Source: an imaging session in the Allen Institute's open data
# A motor cortex neuron that earned water with no sign of control, and sometimes burst after it

For fifteen minutes, one neuron in a mouse's motor cortex was wired to a water spout. When the cell brightened, the spout moved toward the mouth. The mouse drank on 52 of 82 trials, and before each drink the cell's average signal rose to a sharp peak. This looks like a neuron under voluntary control.

It probably was not. The peak before the water was no larger than chance would make it, the cell had been livelier at rest, and measurement noise could have won about three-quarters as many rewards. Its clearest tie to the task was a burst about one second after the water arrived, when it could earn nothing. Meanwhile a neighbouring cell that was active during licking followed the wired cell with a delay of 0.9 seconds, apparently by way of the spout. The session shows a few cortical cells responding to the consequences of a task while giving no sign of learning to control it.

## The circuit and the task

The upper layers of primary motor cortex combine touch, movement and reward signals and pass them to the deeper neurons that drive the body. A brain-computer interface tests how flexibly this circuit can be steered, because the experimenter decides exactly which cell matters. In a published version of this task, using the green calcium indicator GCaMP6s, mice learned within minutes. By trial 40 their success rate had risen by 23% and the chosen cell's response had grown 2.2-fold (bioRxiv preprint, 2026, PMC12991118).

This four-month-old female carried the red indicator jRGECO1a in her cortical neurons. She had also been prepared for labelling of the noradrenaline neurons of the locus coeruleus, but no signal from their axons can be identified here. The ten signals come from hand-picked patches the size of a cell body, which I take to be cortical neurons. They lay within three planes about 50 to 200 micrometres deep and were read about 2.3 times a second. Her previous training is not recorded.

Each trial began with the spout withdrawing and a tone. The chosen neuron, called the conditioned cell, then had ten seconds to bring the spout 7 millimetres forward in eleven steps, after which a lick released water. The spout stepped whenever the cell's brightness exceeded a fixed threshold, and faster the further it exceeded it. The threshold was the cell's median brightness during a minute of rest just before the task. The spout lagged the cell by half a second.

This rule is simple enough to replay. Applied to the cell's recorded signal, it reproduces the outcome of 77 of the 81 fully recorded trials, with a typical error of 0.13 seconds in the spout's arrival. Applied to altered signals, it shows what a different cell would have earned. Percentage changes below are changes in fluorescence relative to a cell's own running median.

## The conditioned cell bursts after the water

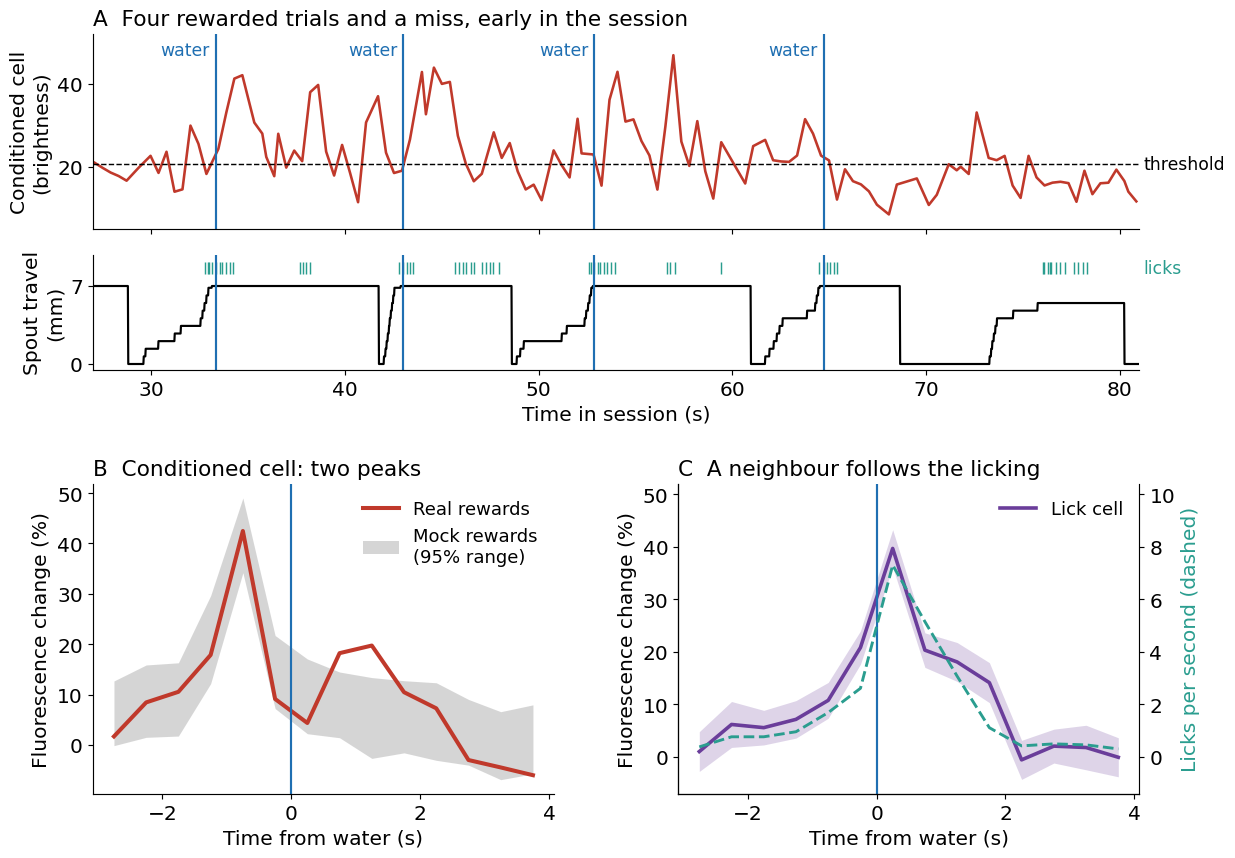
Panel A shows the cell in its liveliest minute of the task. After three rewards in a row it produced a large burst while the spout was already parked at the mouth. Across the session its average response to reward had two peaks, one before the water and one after (panel B).

Some activity after a reward is expected, because rewards occur when the cell is bright and brightness lingers. The fair comparison is with mock rewards: the moments at which the same signal, slid in time against the trials, would have brought the spout home. Between 0.5 and 2 seconds after real water the cell was 16% above its median. After mock rewards it was 6% above (95% range 2 to 11%). Of its 17 large calcium transients, nine peaked in this short window, against about three after mock rewards.

The burst did not track the lick rate. Licking was fastest in the first half second after water, at 7.3 licks a second counting the one that released it, when the cell was only 4% above its median. The cell reached 20% a second later, when licking had slowed to 3.1 a second. Sideways brain movement and the signal shared with other cells accounted for only about a sixth of the response.

The burst was unreliable, however, and strongest early. It averaged 29%, 12% and 9% over successive thirds of the rewards, although it varied so much between trials that the trend is not significant. It remained clear without the first seven rewards, but not in the second half of the session alone (p = 0.09).

Reward responses are known in motor cortex, and its pyramidal neurons respond most strongly when a reward is new (eLife, 2022, PMC8856656). This cell may carry such an outcome signal. It could equally be tied to swallowing or to a shift of posture as drinking ends. Either way, the burst had a cost. After a reward the next trial could not begin until the cell fell quiet, and larger bursts went with longer waits (rank correlation 0.57), stretching the pause from 4.1 to as much as 8.6 seconds.

## The peak before the water is not evidence of control

The earlier peak in panel B reached 42%, between half a second and one second before the water. Mock rewards were preceded by a peak of 42% as well. Any fluctuating signal that triggers a reward will appear to rise just before it.

A cell under control should concentrate its activity in the period when activity counts. This one did not measurably do so. In the two seconds after the tone it stood 4% above its median, against 3% at arbitrary moments. It won 51 of the 81 trials, and its own signal slid to random times won 49 on average (95% range 44 to 54). Modest control could hide in that count: trials filled two-thirds of the session, so even a 10% rise confined to them would beat the slid signal by only about two wins.

One result leans the other way. The cell brightened by 6 to 7 percentage points from just before the tone to just after it. The effect is of borderline significance, but it was as large after missed trials, when the cell did not first have to fall quiet. The cell may respond weakly to the start of a trial.

There is no sign of a steady effort through trials and pauses alike. In the minute of rest, with no tone or water, the cell made four large transients, against about one a minute during the task, and the biggest matched any it made later. Replayed as trials, that resting signal wins almost every time. The cell needed no task to burst, and its threshold was set while it was unusually lively.

## Noise could earn most of the rewards

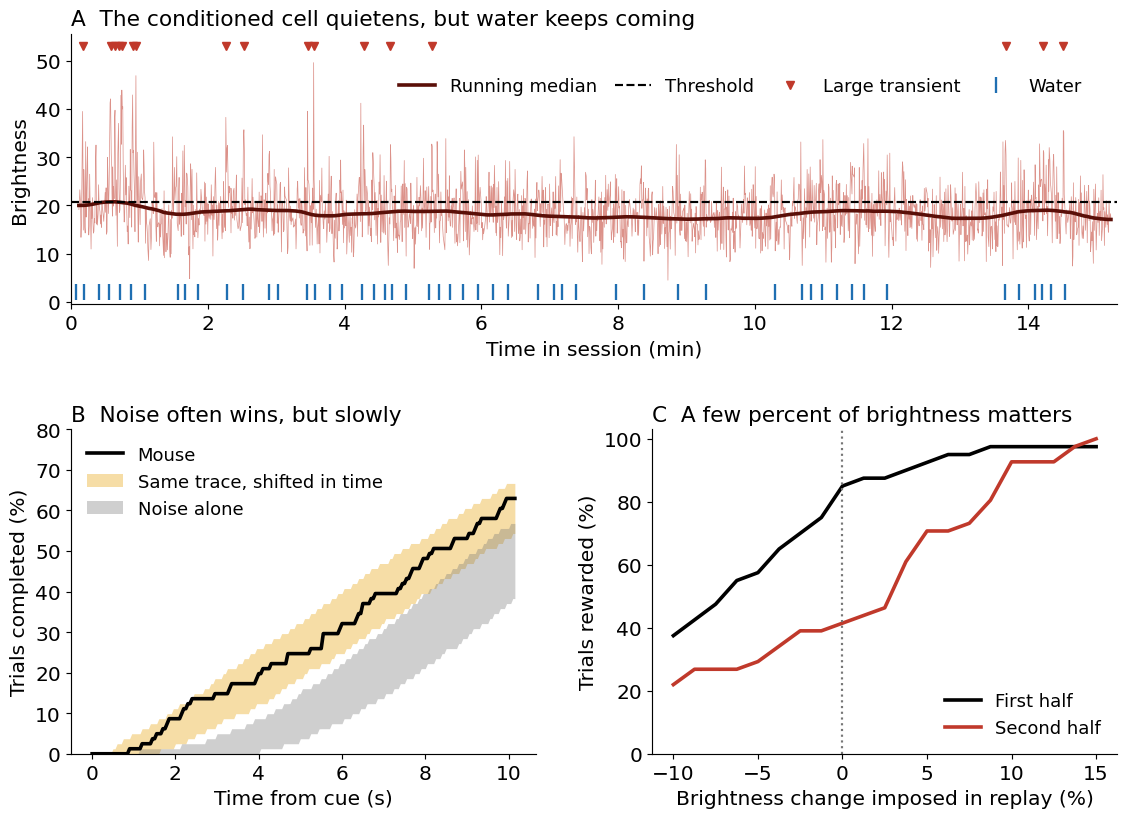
The conditioned cell was the dimmest of the ten, though all were noisy. From one reading to the next its brightness jittered by 23% of its typical level (18 to 25% in the others), and this jitter made up about two-thirds of its variance. The threshold lay only 10 to 16% above its typical brightness, well inside the jitter (panel A). Upward flickers moved the spout forward and downward flickers did not move it back, so the spout acted as a ratchet.

A signal made only of the cell's slow baseline plus random noise of this size wins 38 of 81 trials (95% range 31 to 46), or about 27 if the noise is a tenth smaller. The real cell's 51 is more, and the difference shows most in speed (panel B). The real cell completed 12 trials in under three seconds, whereas noise completed about one. Real bursts therefore produced the quick successes, and noise was sufficient for most of the slow ones. For 8.4 minutes in mid-session the cell produced no large transient at all, yet the mouse collected 23 rewards in 44 trials.

Some of the jitter may be brief firing. In mice of this kind the indicator's signal halves in 110 to 180 milliseconds (PLoS One, 2018, PMC6181368), so a short burst could show in just one reading. Most of it is probably photon noise, because the jitter's variance per unit of brightness was lower in this cell than in any of its neighbours.

This suggests a reason for the lack of learning, though one session cannot prove it. Reinforcement can strengthen a pattern of activity only if that pattern makes reward more likely. When water often follows events in the light detector, the circuit is rewarded for whatever it happened to be doing.

## Success fell as the cell dimmed and quietened

The mouse won 33 of the first 41 trials and only 19 of the last 41. She had not lost interest in water. In the two halves she collected it 0.10 and 0.08 seconds after the spout arrived, and made 8.4 and 8.3 licks in the following two seconds.

The conditioned cell's median brightness fell by about 5% between the halves. With a fixed threshold inside the noise, that is a large change (panel C). Restoring the 5% raises the replayed score for the second half from 17 to 29 of 41. Noise riding on the sinking baseline declines from 58% to 37% success, which is about two-thirds of the real drop. The dimming was widespread: the other nine cells lost a median of 12% from start to finish, although one brightened by 15%. Bleaching or a slow drift of focus is the likely cause, though less firing would also lower the median. The microscope's tracking of brain movement worsened abruptly at 7.5 minutes, just as success fell, and may have contributed.

The cell also seems to have become less active. Fourteen of its 17 large transients came in the first 5.3 minutes, and seven in the first minute alone. A general loss of sensitivity does not explain this, because the most responsive neighbour held its response at 40%, 41% and 38% across thirds of the rewards. Waning arousal, habituation to reward, or this one cell slipping out of focus could each be responsible.

## One neighbour carries most of the licking signal

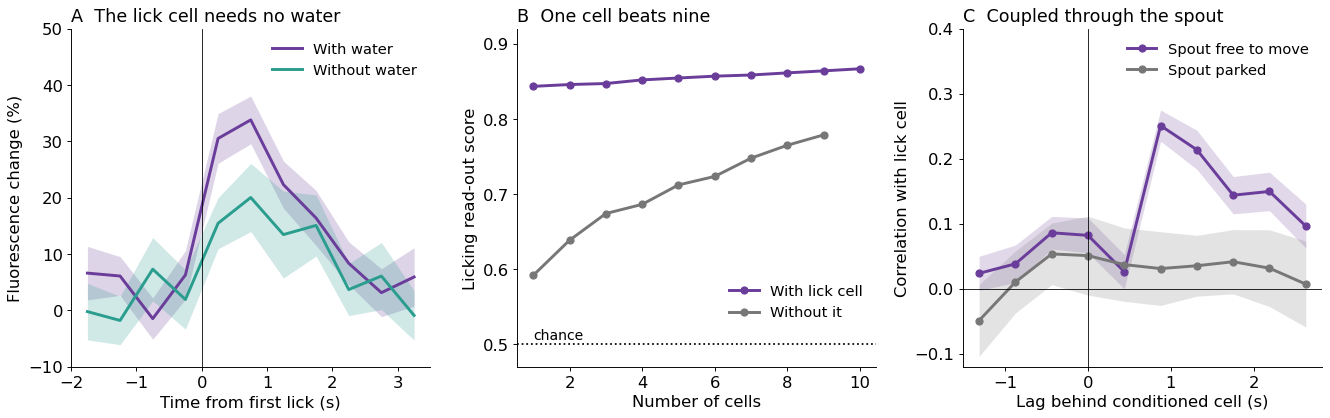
That neighbour, which I call the lick cell, was the most dependable neuron in the sample. It rose by 40% in the half second after water, was above its median on 44 of the 47 rewards with a reading in that window, and closely traced the lick rate (first figure, panel C).

It did not need water. On some trials the spout stalled within reach of the tongue but short of the rewarded position, and the mouse licked the dry spout. The cell peaked at about 20% in 21 bouts without water, compared with 34% in 37 rewarded bouts (panel A above). It began to rise in the quarter second before the tongue first made contact. The brain shifted sideways by about 0.3 micrometres during licking, but allowing for measured movement and shared background left more than four-fifths of the response intact.

This single cell distinguished two-second periods of sustained licking from periods without licks with a score of 0.84, on a scale where 0.5 is chance and 1 is perfect, tested on held-out stretches of the session. All ten cells together reached 0.87. The other nine together reached 0.78, helped by the conditioned cell, which brings the spout within reach; singly they averaged 0.59 (panel B). Three of these neighbours brightened by 6 to 7% during licking, little enough to come from the surrounding mesh of axons and dendrites.

Licking information was thus concentrated in one cell and thinly spread over several others. The lick cell probably receives input related to preparing or making mouth movements. Its timing also differs from the conditioned cell's by about a second, so the two mark different stages of the same drink.

## The spout links the two cells

When the conditioned cell crossed its threshold, the lick cell brightened about 0.9 seconds later (panel C). Seen alone, this might suggest a slow pathway through the cortex from one to the other.

The task supplies a test, because between the end of one trial and the start of the next the conditioned cell cannot move the spout. While the spout was free to move, the conditioned cell's excess over threshold predicted the lick cell's activity 0.7 to 1.4 seconds later with a correlation of 0.26 (95% interval 0.21 to 0.32). While the spout was parked, the correlation was 0.04 (−0.07 to 0.17). The conditioned cell was not silent in those periods, since they contain its bursts after reward.

The delay fits a route through the outside world. Half a second passes before the spout moves, and the lick cell responds within roughly another 0.4 seconds. The link does not require the tongue to touch the spout. With no licks registered nearby, the correlation was still 0.19, and the lick cell was 13% brighter just after a step than when the spout stood still.

The lick cell may therefore sense the spout's approach, by sound or through the whiskers, or it may accompany licks at the air that the sensor misses. The mouse is also in a different state while drinking, so the comparison is not perfectly controlled. Still, the simplest reading is that feedback about the spout reached this patch of cortex promptly. What the circuit lacked may have been a dependable relation between that feedback and its own firing.

## Two cells made most of the large bursts

The ten cells produced 59 large transients in fifteen minutes, counting only events in which two successive readings averaged nearly three times the noise. A typical one peaked 86% above baseline and lasted about 0.8 seconds, or two readings, at half height. The lick cell made 22 and the conditioned cell 17, so two cells supplied two-thirds of the total. Five cells made two or fewer, and their signals were barely distinguishable from noise. Weak firing would be invisible at this noise level, so these counts describe bursts and understate total activity.

The average correlation between pairs was 0.04 and the highest was 0.13, so it is unlikely that any cell was counted twice. The cells need not have been independent, however. Noise so dominates these signals that even perfectly shared activity would give an average below about 0.1.

One neighbour brightened by 8% at the start of a trial, and another by about as much when the spout arrived. No cell responded reliably when a trial timed out without water. Three had no reliable relation to tone, spout, licking or reward, and one of those produced the largest event of the session, a 185% rise lasting nearly two seconds. That event and another in the same cell came within four seconds of the session's two largest shifts of the brain, of 3 to 4 micrometres. The cell may fire with body movements, although the shifts themselves could have altered its signal.

## What the session adds up to

In this small sample from one mouse, the reliable activity of upper motor cortex accompanied the approach of the spout and the drink. The spout advanced, one cell rose with the approach and the licking, and a second cell sometimes burst as the drink wound down. The tone, which announced the chance to act, had little effect.

Other work shows that this circuit can learn to drive a chosen neuron within tens of trials. My guess is that it did not here because the chosen cell's spontaneous bursts and noise delivered water regardless, its task-related burst came too late, and slow dimming worsened the odds. A success rate of 63% and a sharp peak before reward were both possible without any detectable learning.

